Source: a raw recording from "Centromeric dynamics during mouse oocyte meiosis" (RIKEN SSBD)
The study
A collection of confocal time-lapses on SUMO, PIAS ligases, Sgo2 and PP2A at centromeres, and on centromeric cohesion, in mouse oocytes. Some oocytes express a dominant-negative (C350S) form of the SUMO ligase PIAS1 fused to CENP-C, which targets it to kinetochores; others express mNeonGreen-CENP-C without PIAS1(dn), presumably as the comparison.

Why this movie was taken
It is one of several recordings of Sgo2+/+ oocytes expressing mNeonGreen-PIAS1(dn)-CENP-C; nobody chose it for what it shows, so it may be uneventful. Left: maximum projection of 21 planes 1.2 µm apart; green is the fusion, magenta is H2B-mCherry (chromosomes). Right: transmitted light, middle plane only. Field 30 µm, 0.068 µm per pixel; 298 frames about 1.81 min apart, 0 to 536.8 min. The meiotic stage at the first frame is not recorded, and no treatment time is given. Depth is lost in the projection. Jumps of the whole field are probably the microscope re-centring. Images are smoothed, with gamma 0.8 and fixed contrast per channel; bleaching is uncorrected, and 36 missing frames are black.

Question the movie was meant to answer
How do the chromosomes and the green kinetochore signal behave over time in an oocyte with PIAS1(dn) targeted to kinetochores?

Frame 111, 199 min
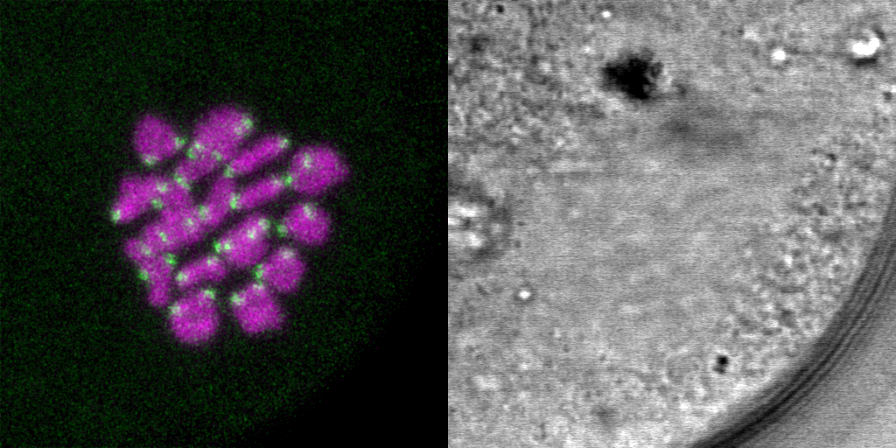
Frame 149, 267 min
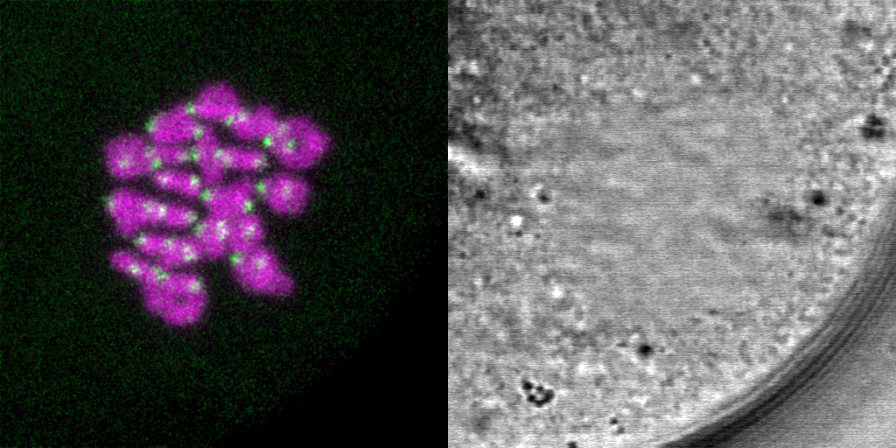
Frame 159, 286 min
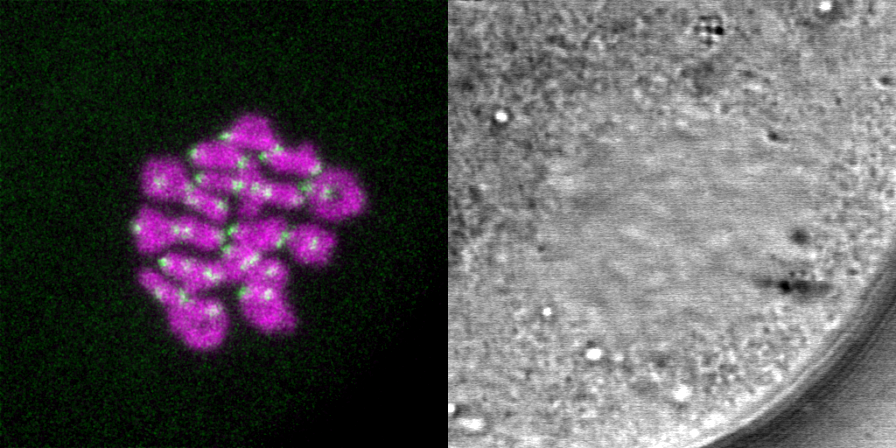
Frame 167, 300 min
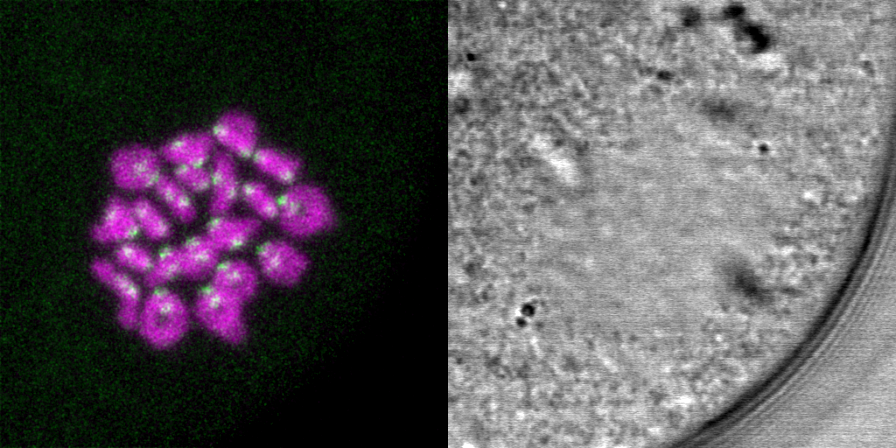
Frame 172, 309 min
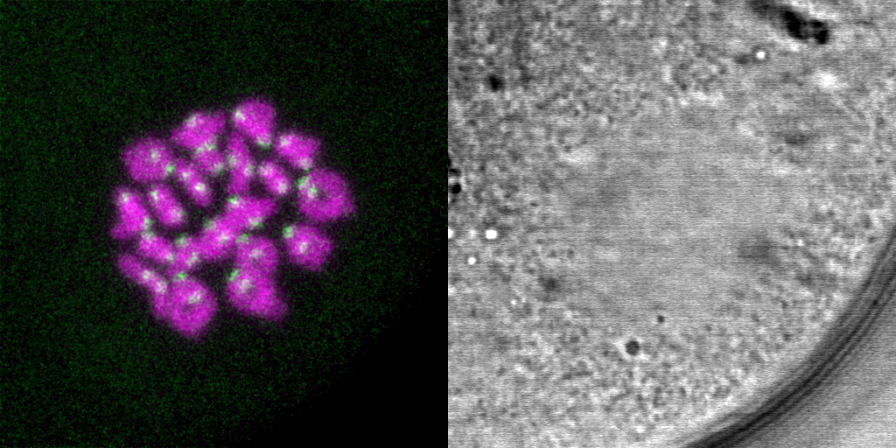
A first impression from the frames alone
The spindle axis may precess in one net direction instead of wobbling at random. Seen: by eye on the contact sheets, the projected axis of the inner bivalents drifts mostly the same way. It is about 70° from the field's horizontal at 137 min, 50° at 168, 30° at 199-230, -12° at 260, -50° at 300-309, -70° at 343-352, near vertical at 363-432, and about 60-65° again by 501-537. That is close to half a turn, with only small reversals. From about 260 min the ring bivalent and the pointed rim bivalent keep roughly the same places, so the plate is not simply spinning in its own plane. Inference: the tilt direction of a nearly end-on plate circles like a wobbling coin. The notes describe the short reversible swings as wobble and do not report this long drift. A directional torque from cytoplasmic flow, cortical actin or microtubules, or steady rolling of the oocyte, could produce it. The angles are rough estimates from sampled frames.

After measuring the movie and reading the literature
An undivided egg's spindle slowly tipped over
In one mouse egg cell that did not divide during nine hours of filming, the axis of the chromosome-sorting spindle slowly tipped over by about 100 degrees, mostly one way; it did not circle like a wobbling coin, and whether the spindle turned inside the cell or the whole cell rolled could not be tested.

What could not be tested comes first: whole-oocyte rolling, true 3D orientation, and any force. Everything below is one oocyte unless stated.

The oocyte forms a metaphase I plate within about an hour and shows no anaphase in 537 min. The first reader saw the projected spindle axis drift mostly one way. That is correct. Chromosome texture and homologous-kinetochore displacement agree to a median 3.4° and give about -180° from 137 to 537 min, almost all by 410 min. Reversals reach 39-48°. Overlays confirm the track.

The 'wobbling coin' reading is not supported. Projected kinetochore separation shrinks to about 1.0 µm near 300 min and grows again on the other side. From foreshortening, the axis follows one great circle (5° rms), turning about 103° (85-125° depending on bivalent length) and passing 14-19° from the line of sight. It tipped over; the maximum projection turns that into a half turn. The pointed rim bivalent keeps its place by eye, although automatic registration was ambiguous outside frames 159-211.

The turning axis lies close to the nearest-cortex direction, about -36° against -33°, as if the spindle turned like a compass needle. This holds in 1 of 2 oocytes with a usable edge: in control L8 the two differ by about 90°, though L8 hardly turned. L4's edge was out of view and its fit is withdrawn. A chance match is about 11% likely. Rolling of the whole cell about the same line would look identical.

Directional bias is unproven. Sign-flip tests give p 0.001-0.03 in the post hoc window, 0.04-0.12 from plate formation and 0.1-0.33 from frame 1. A matched memoryless walk reaches the observed swing in 2-5% of runs, with thresholds set by the data. Slow, weakly persistent wandering is the modest conclusion.

Across oocytes, 2 of 4 testable ones swing over 100°: this one and CENP-C control L4, which then partly reverses. CENP-C L8 and PIAS1(dn) L6 show no net drift; two siblings divide too early. So PIAS1(dn) is not implicated. The two long swings are in the undivided oocytes, which had the longest time to wander (inference).

The record says nothing on orientation, and the source paper was not found. The nearest paper opened, PMC8448345, reports 10 of 35 drug-treated second-division spindles spinning round the periphery. What remains new is small: an hours-long tip-over of a first-division spindle, cause unknown.

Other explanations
1. Steady or persistent torque on the spindle (flow, actin or microtubules), about 20%. For: random-walk simulation reaches the observed swing in only 2-5% of runs, MSD exponent 1.0-1.3. Against: p 0.04-0.33 when the window is not chosen post hoc; L4 reverses; L8 and L6 show no net drift; block autocorrelations are mostly near or below zero. Mechanism untested.
2. Whole-oocyte rolling, about 25%, untestable here. The cortex direction does not turn with the axis, which argues against rolling about the optical axis. Rolling about the line from cell centre to spindle would leave outline and spindle position unchanged, and the measured turning axis is close to that line.
3. Random wandering without persistence: included in the 50% above; disfavoured but not excluded at the 2-5% level.
4. Constant-tilt precession (wobbling coin), about 5%. Against: tilt falls from about 54° to about 17° and rises again on the other side; a single great circle fits to 5°.
5. In-plane spin of the plate, below 5%. Against: rim landmark by eye; the automatic check was inconclusive for most frames.
6. Measurement, sampling or projection artefact as the whole explanation, below 5%: all frames, two methods, continuous track. Projection does exaggerate the angle.
7. PIAS1(dn) effect, below 5%: a swing over 100° occurs in a CENP-C control, and PIAS1(dn) L6 has none.

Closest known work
PMC8448345 (opened): live 3D tracking in mouse oocytes. Metaphase II spindles are held parallel to the cortex; after activation with a PLK1 inhibitor 10 of 35 spindles make a directional 'spin around the cell periphery'. Same: slow directional reorientation of an off-centre mouse oocyte spindle. Differs: second division, anaphase, drug-treated, and travel round the periphery. Left as new: only an hours-long tip-over of the metaphase I axis in one untreated-by-drug oocyte (two with L4), cause unknown.
PMC7054987 (abstract only): active diffusion centres large objects in prophase I and meiosis I oocytes; position, not orientation, in the abstract.
PMC6168559 and PMC7341875 (abstracts only): meiosis I spindle migration and speed; no orientation wandering in the abstracts.
The searches covered titles and abstracts of open papers only.

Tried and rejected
Ellipse minor axis as spindle axis: fails when the plate is near face-on. Whole-image rotation registration: ambiguous outside frames 159-211. Cortex fit in L4: withdrawn, edge mostly out of view. 'Stays parallel to the cortex' as independent evidence: partly trivial, because an axis near the optical axis is far from any in-plane direction; in this cell the median angle is 54-79° for any reference direction and is highest near 140-150°. Granule tracking for rolling: not attempted, as rolling about an in-plane radial line moves granules mostly in depth.

